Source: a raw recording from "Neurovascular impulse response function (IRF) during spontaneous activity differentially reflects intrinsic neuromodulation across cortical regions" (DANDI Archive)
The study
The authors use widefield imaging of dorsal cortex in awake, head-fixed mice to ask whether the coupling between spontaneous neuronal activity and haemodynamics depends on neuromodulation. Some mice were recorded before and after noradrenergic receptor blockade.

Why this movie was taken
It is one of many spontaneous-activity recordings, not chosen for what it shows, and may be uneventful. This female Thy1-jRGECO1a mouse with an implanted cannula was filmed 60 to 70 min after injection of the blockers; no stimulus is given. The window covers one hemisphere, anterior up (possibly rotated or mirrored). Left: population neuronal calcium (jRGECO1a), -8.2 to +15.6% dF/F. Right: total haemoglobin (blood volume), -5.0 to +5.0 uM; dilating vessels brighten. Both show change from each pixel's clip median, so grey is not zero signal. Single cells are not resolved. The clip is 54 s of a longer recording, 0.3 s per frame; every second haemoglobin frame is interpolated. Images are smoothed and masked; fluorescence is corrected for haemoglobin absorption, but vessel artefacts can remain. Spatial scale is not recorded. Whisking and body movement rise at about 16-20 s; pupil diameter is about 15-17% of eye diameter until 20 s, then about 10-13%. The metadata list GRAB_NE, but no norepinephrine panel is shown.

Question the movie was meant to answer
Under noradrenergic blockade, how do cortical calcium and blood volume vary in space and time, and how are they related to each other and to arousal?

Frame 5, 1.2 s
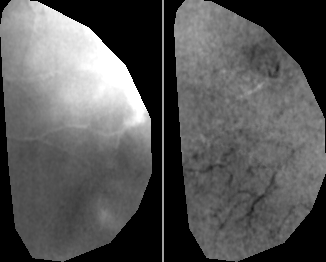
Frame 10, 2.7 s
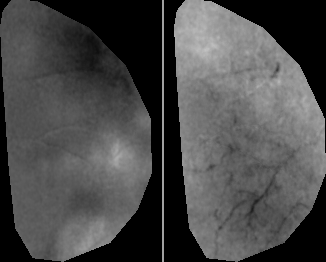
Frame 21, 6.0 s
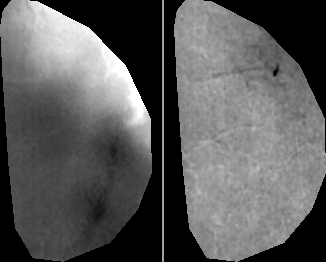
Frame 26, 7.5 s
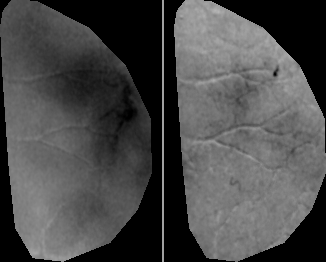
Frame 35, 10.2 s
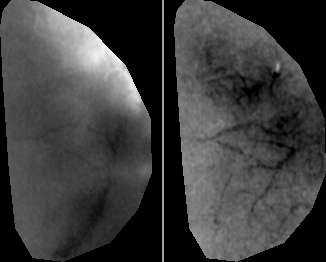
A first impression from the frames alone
Similar anterior surges are followed by very different frontal arterial responses. Frames: anterior jRGECO1a reaches the top of the scale at 1.2, 6.0 and 34.2 s over much the same territory. After 1.2 s frontal blood volume rises mildly. After 6.0 s there is little rise, and by 9.0-10.2 s nearby anterior tissue is losing blood. After 34.2 s the frontolateral artery and its tissue fill strongly (35.4-36.9 s). Inference: neurovascular gain is not fixed within one minute, even with adrenergic receptors blocked. Dilator release may sum over clustered bursts, or the response may depend on the phase of a vasomotor cycle. Caveat: the 34.2 s surge sits between bursts at 32.7 and 35.4 s, so summed activity may explain it. However, 6.0 s also followed a 4.8 s burst.

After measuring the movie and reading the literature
Similar frontal activity bursts, different blood-volume swings
Three similar-looking bursts of activity in frontal mouse cortex were followed by unequal blood-volume changes, but three events cannot show that the link between activity and blood flow itself changed, and differences this large are expected from background vascular swings.

Three times in this clip a wave of calcium lights up the frontal and anterolateral cortex of one mouse under noradrenergic blockade. The first reader saw different blood-volume responses and inferred that neurovascular gain is not fixed.

The test that would decide this came out mixed. A single linear kernel on local calcium, with the events held out, gives blood-volume levels after the surge to within one residual SD for 3 of 3 events, but fails for the rise from onset: about 0.5 uM predicted each time, against 1.96, 0.02 and 2.13. Models with vascular state and an interaction term still underpredict two of the three.

What is seen: 3 of 3 surges are closely matched, with map correlations 0.92-0.96 and mean amplitudes 12-14%. Only 1 of 3 responses is weak. Blood volume climbs 2.55 uM after 1.2 s and 2.64 after 34.2 s, so the first is not mild; after 6.0 s it climbs 0.95 and then falls to -2.2. The frontal artery is fullest after 34.2 s partly because it started high.

What is inferred: these differences need no gain change. The 34.2 s surge belongs to a run of frontal bursts, with 12 %.s of calcium around it against 4.9 and 3.1. Blood volume also swings near 0.1 Hz. With fixed gain and slow residual noise, a spread of rises as large as observed arises in 45% of simulations; fitted event gains cannot be told from one, and 34.2 s has the lowest. A multiplicative term helps in 1 of 5 clips, not this one. Simple summation is not well supported either: across 15 surges, calcium within 2 s does not rank the rises (rho 0.04). The swing and noise may dominate; for rises, vascular state alone does as well as state plus calcium, though that comparison favours state.

Matched surges differ no more than random moments here (6 pairs); large differences appear in 1 of 4 other movies, less in 2, and the pre-blockade clip had no pair. Blockade-specific claims are therefore untested.

Processing could contribute. Calcium is kept every 0.3 s without averaging, and thinning it further lowers kernel r from 0.82 to 0.70; missed bursts may explain poor prediction. Clipping, interpolation and median subtraction cannot create 2 uM differences.

Vasomotion near 0.1 Hz that spoils kernel prediction is known (PMC12715225), as are fixed filters about 3 s wide in awake mice (PMC9235295). The source paper could not be opened; its abstract addresses IRF failure at high arousal. Little is left as new.

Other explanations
1) True change of neurovascular gain within a minute. For: the rises are not predicted by a fixed kernel; a multiplicative drive-by-state term improves prediction in 1 of 5 clips, another blockade mouse (R2 0.75 to 0.81). Against: no help in the other 4 of 5, including this clip; event gains indistinguishable from 1; matched pairs differ about as much as random time pairs (1.42 against 1.30 SD, 6 pairs). About 12%.
2) Vascular swing alone, calcium irrelevant to the differences. For: two frequencies, 0.09 and 0.11 Hz, hold 68% of HbT power; state alone predicts rises as well as state plus calcium. Against: state includes the onset value subtracted to make the rise, so much of this is regression to the mean (rho onset-rise -0.85 at surges, -0.75 at all times); calcium adds for levels. Also, the same mouse's 30-40 min clip has large differences with only 11% of HbT power in that band. About 18%.
3) Sampling artefact (missed bursts, clipping, interpolation). Further decimation lowers kernel r from 0.82 to 0.79 and 0.70, so undersampling plausibly hides part of the drive. It cannot create the HbT differences of up to 2 uM. About 10% as the main cause of poor prediction.
4) Arousal: whisking and movement rise only at 16-20 s and pupil falls after 20 s, so the 1.2 and 6.0 s events share a state yet differ.

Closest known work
Nearest: PMC12715225 (opened by passages): vasomotion near 0.1 Hz, distinct from spontaneous neurovascular coupling, degrades kernel prediction; high-pass filtering raised r from 0.38 to 0.55. Same: slow vascular swing mixed with neural drive. Differs: urethane-anaesthetised rats, LFP.
PMC9235295 (opened by passages): awake-mouse fUSI is predicted by firing smoothed with a fixed filter about 3 s wide. Same: summation over seconds, incomplete prediction. Differs: spikes, no blockade.
PMC4922613 (opened by passages): haemodynamics as a local component plus large global fluctuations varying from trial to trial. Differs: visual stimuli, pupil-linked.
PMC7758068 (opened by passages): larger HbT fluctuations in sleep; relevant only if this mouse was drowsy, not measured.
PMC11177117 (opened by passages): the imaging method only.
PMC5206542: tried, not in the open collection.
Left as new: only that such variability is visible in one adrenergically blocked mouse; no mechanism.

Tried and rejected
Ridge FIR trained only away from the events: R2 -0.1 to -0.4, predicted 34.2 s rise about 0.1. Peak calcium as predictor of rise: rho -0.14, 15 surges. Calcium 0.3-3 s after the surge: rho 0.33, not significant; calcium +/-2 s around it: rho 0.04, which speaks against simple summation. Prior 3 s calcium: rho -0.65, confounded with starting HbT. Starting HbT: rho -0.85, but -0.75 at all times. Circular shift: CV r 0.62 against null 95% 0.52, maximum 0.59. Surrogate test: its residuals could themselves hide gain changes; low power. FIR CV in the anterior 42%: above null 95% in 3 of 5 clips (this clip only barely, 0.33 against 0.31; the two other blockade mice 0.57), below it in the same mouse's other two (0.33 against 0.41; -0.08 against 0.27). Adding HbT state for levels helps in this clip, slightly in one other mouse (0.72 to 0.77), not in another (0.75 to 0.73), and nothing predicts the same mouse's 30-40 min clip. For the frontal artery at 24.6 s the integrated calcium was negative yet HbT rose 1.3 uM. Pre-blockade comparison and the full 10 min, 10 Hz recording: not available as raw maps here.

